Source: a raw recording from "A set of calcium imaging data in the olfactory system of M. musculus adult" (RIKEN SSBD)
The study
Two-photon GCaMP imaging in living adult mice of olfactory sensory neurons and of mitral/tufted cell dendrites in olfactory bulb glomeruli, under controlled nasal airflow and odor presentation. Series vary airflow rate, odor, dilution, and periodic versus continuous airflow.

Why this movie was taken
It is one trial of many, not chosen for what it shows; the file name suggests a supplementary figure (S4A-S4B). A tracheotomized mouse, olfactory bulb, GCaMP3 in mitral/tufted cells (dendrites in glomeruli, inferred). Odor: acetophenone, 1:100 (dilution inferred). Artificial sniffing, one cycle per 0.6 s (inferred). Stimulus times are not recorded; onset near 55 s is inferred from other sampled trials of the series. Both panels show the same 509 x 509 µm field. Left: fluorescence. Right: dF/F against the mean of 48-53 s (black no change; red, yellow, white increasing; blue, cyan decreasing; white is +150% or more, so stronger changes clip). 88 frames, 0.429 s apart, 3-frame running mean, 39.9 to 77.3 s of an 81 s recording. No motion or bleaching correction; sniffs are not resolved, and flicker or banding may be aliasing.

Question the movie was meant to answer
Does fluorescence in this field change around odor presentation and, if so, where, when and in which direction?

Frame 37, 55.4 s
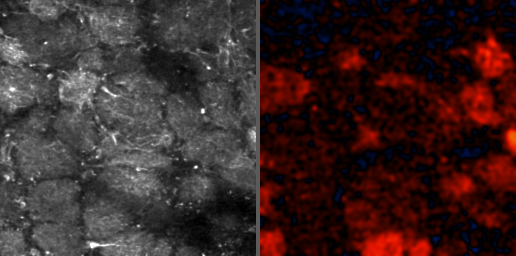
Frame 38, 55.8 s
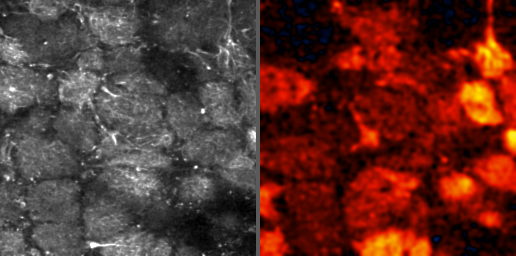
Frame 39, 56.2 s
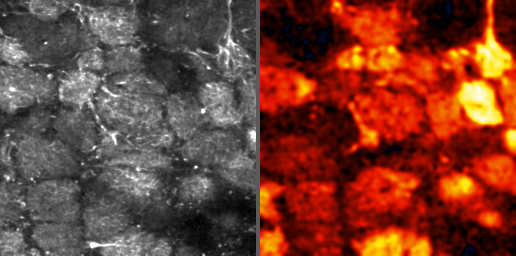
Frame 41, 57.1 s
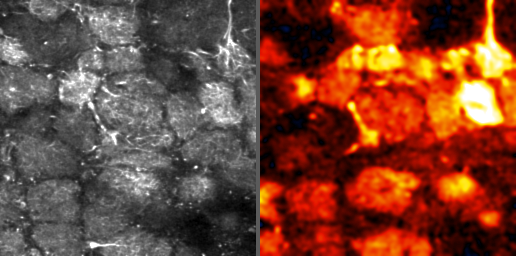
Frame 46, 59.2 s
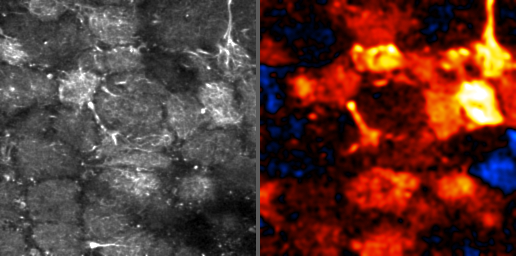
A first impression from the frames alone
Excitation turns into sustained suppression one territory after another, beside a glomerulus that stays excited. Seen: the edge territories are excited first, cross their pre-odor level at about 58.0 s and stay low. The adjoining territory crosses about 2.5 s later, across nearly its whole outline. Its border with the still-excited glomeruli is sharp. Known: interneurons can inhibit tufts, and mitral/tufted suppression elsewhere mostly came with less glutamate. Inference: the delay and the order suggest either inhibition that must outgrow each tuft's own drive, or adaptation of different receptor inputs. The earliest and stronger responder reversing first and deepest would fit adaptation or feedback at least as well as lateral inhibition.

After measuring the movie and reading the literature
Some odor-excited brain patches reverse into lasting suppression
In one recording of a mouse's smell center, 6 of 53 patches that brightened with an odor fell clearly below their starting level within about 3 to 5 seconds of its onset, three of them beside a patch that stayed bright and three about 400 micrometers from it, and 5 of the 6 were still low nine seconds after the odor ended; the cause was not tested.

First what cannot be tested: there is no repeat, no-odor or sensory-input movie, so neither repeatability nor cause is established. 

Seen. In one trial, 6 of 53 odor-excited territories fall clearly below their pre-odor level while the odor is still on; the count is 6 in all five clusterings and with another baseline window. Three are those the reader described. Two edge structures cross zero at 57.6-57.7 s and settle near -0.30 and -0.24; the adjoining territory peaks at only +0.17, crosses at 60.1 s and settles at -0.14, while the glomerulus above stays near +0.9. The lowest comparable dip among 2,000 pre-odor patches was -0.024. The running mean covers 1.3 s and cannot create a 2.4 s lag or a lasting fall; normalising to 48-53 s was checked with another window; scattered light from the bright neighbour would raise, not lower, its surroundings. The stills are an excerpt, but all 88 frames were measured.

Cause, untested. The title's 'beside a glomerulus that stays excited' invites inhibition by that neighbour. Against it, the other three reversing territories lie about 400 um away and cross at about 58-60 s, and none of the six rebounds by more than 0.02 when the strong glomerulus drops by 0.77. But this test is biased: light scattered from the strong glomerulus disappears at the same time. The gap beneath it falls by 0.036 display units, against 0.050 of suppression in the adjoining territory, so a partial rebound could be hidden there; much less can be hidden in the edge territory (0.011 against 0.079).

My reading (about 55%) is slow adaptation or feedback within each glomerulus's own pathway, taking away activity present before the odor. Among the six, stronger responders go deeper (rho -0.89), but across the field a larger peak goes with a higher late level (rho +0.65), 47 of 53 responders do not reverse, and onset speed is a poor predictor. After the odor 12 of the 47 also fall below -0.08, compatible with unmasking, but non-responding tissue falls to -0.03 as well, so a field-wide change contributes. Slow, broad or cortical inhibition remains possible (25%).

Nearest print: PMC8059884 reports adapting, suppressive and biphasic glomerular signals in glutamate and calcium; PMC5719977 and PMC4585128 report adaptation and habituation to long odors; PMC6367436 finds strong lateral inhibition scarce. What is left is the staggered timing and the 9 s persistence (5 of 6 territories) in one trial. The likely source paper could not be read, and its Fig. S4 may already plot it.

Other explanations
1. Lateral inhibition mainly from the strongest glomerulus: about 13%, for the three nearby structures only. For: contact; and a partial rebound in the adjoining territory could be hidden, because light scattered from the strong glomerulus vanishes at the same moment (gap beneath it falls 0.036 display units; the adjoining territory's whole suppression is 0.050). Three of its upper rows rise by 0.011-0.022. Against: the edge territory is deeper, and a nearby dark region falls only 0.011 against its 0.079 suppression, so little rebound can be hidden there; three distant territories reverse too; the elongated neighbour stays excited. 
2. Broad inter-glomerular or cortical-feedback inhibition that builds up and decays slowly: about 25%. For: scattered, selective reversal; inhibition unrelated to distance is known. Against: must stay for 9 s after the odor. 
3. Artefact: about 4%. Bleaching, drift, display and baseline choice are checked; scattered light has the wrong sign; a small focus or blood-volume change could give the general -0.03 after the odor, not -0.1 to -0.3 in outlined territories during it. 
4. Airflow change altering mechanosensory drive: about 3% as sole cause; may add to the post-odor fall. Airflow is not recorded.

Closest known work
PMC8059884 (opened in passages): nearest. Glutamate and calcium imaged on M/T dendrites; adapting, suppressive and biphasic responses, biphasic glutamate in 3.5% of glomerulus-odor pairs. Same: excitation then suppression in a glomerulus. Differs: 3-4 s odors; the passages read show no staggered order among neighbours nor suppression 9 s after the odor. Only that timing and persistence, in one trial, is left as new. 
PMC5719977 (opened): mitral cells adapt to continuous odor; somata, background-odor design. 
PMC4585128 (opened): a 30 s odor reduces later responses, attributed to peripheral input; wide-field, later pulses rather than level during the odor. 
PMC6367436 (opened): strong lateral inhibition is scarce (about 5% of surrounding glomeruli) and its rate is roughly constant to 1 mm. 
PMC11908152 (opened): excited and suppressed M/T glomeruli across concentration, not time. 
PMC13116878 (opened): glomerulus-specific basal activity, partly driven by airflow, that could be lost below baseline.

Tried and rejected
Drift, repeated frames, bleaching, display decoding, baseline slope and baseline window: none explains it. Clustering choice: 6 reversing territories in all five versions. A suppression wave across the adjoining territory: not supported. Distance to the strong glomerulus: 10% of blocks suppressed within 80 um, 17-21% at 80-160 um, 2-5% at 160-300 um, 13% at 300-500 um, so there is some excess nearby as well as far reversals. Integrated response versus late level (rho 0.95) dropped as circular. Brighter resting fluorescence and larger pre-odor fluctuation go with a deeper post-odor level (rho about -0.39 each): suggestive only. My earlier claim that most responders share a post-odor suppression was too wide: non-responding tissue also falls to -0.03, and at -0.08 only 18 of 53 remain.

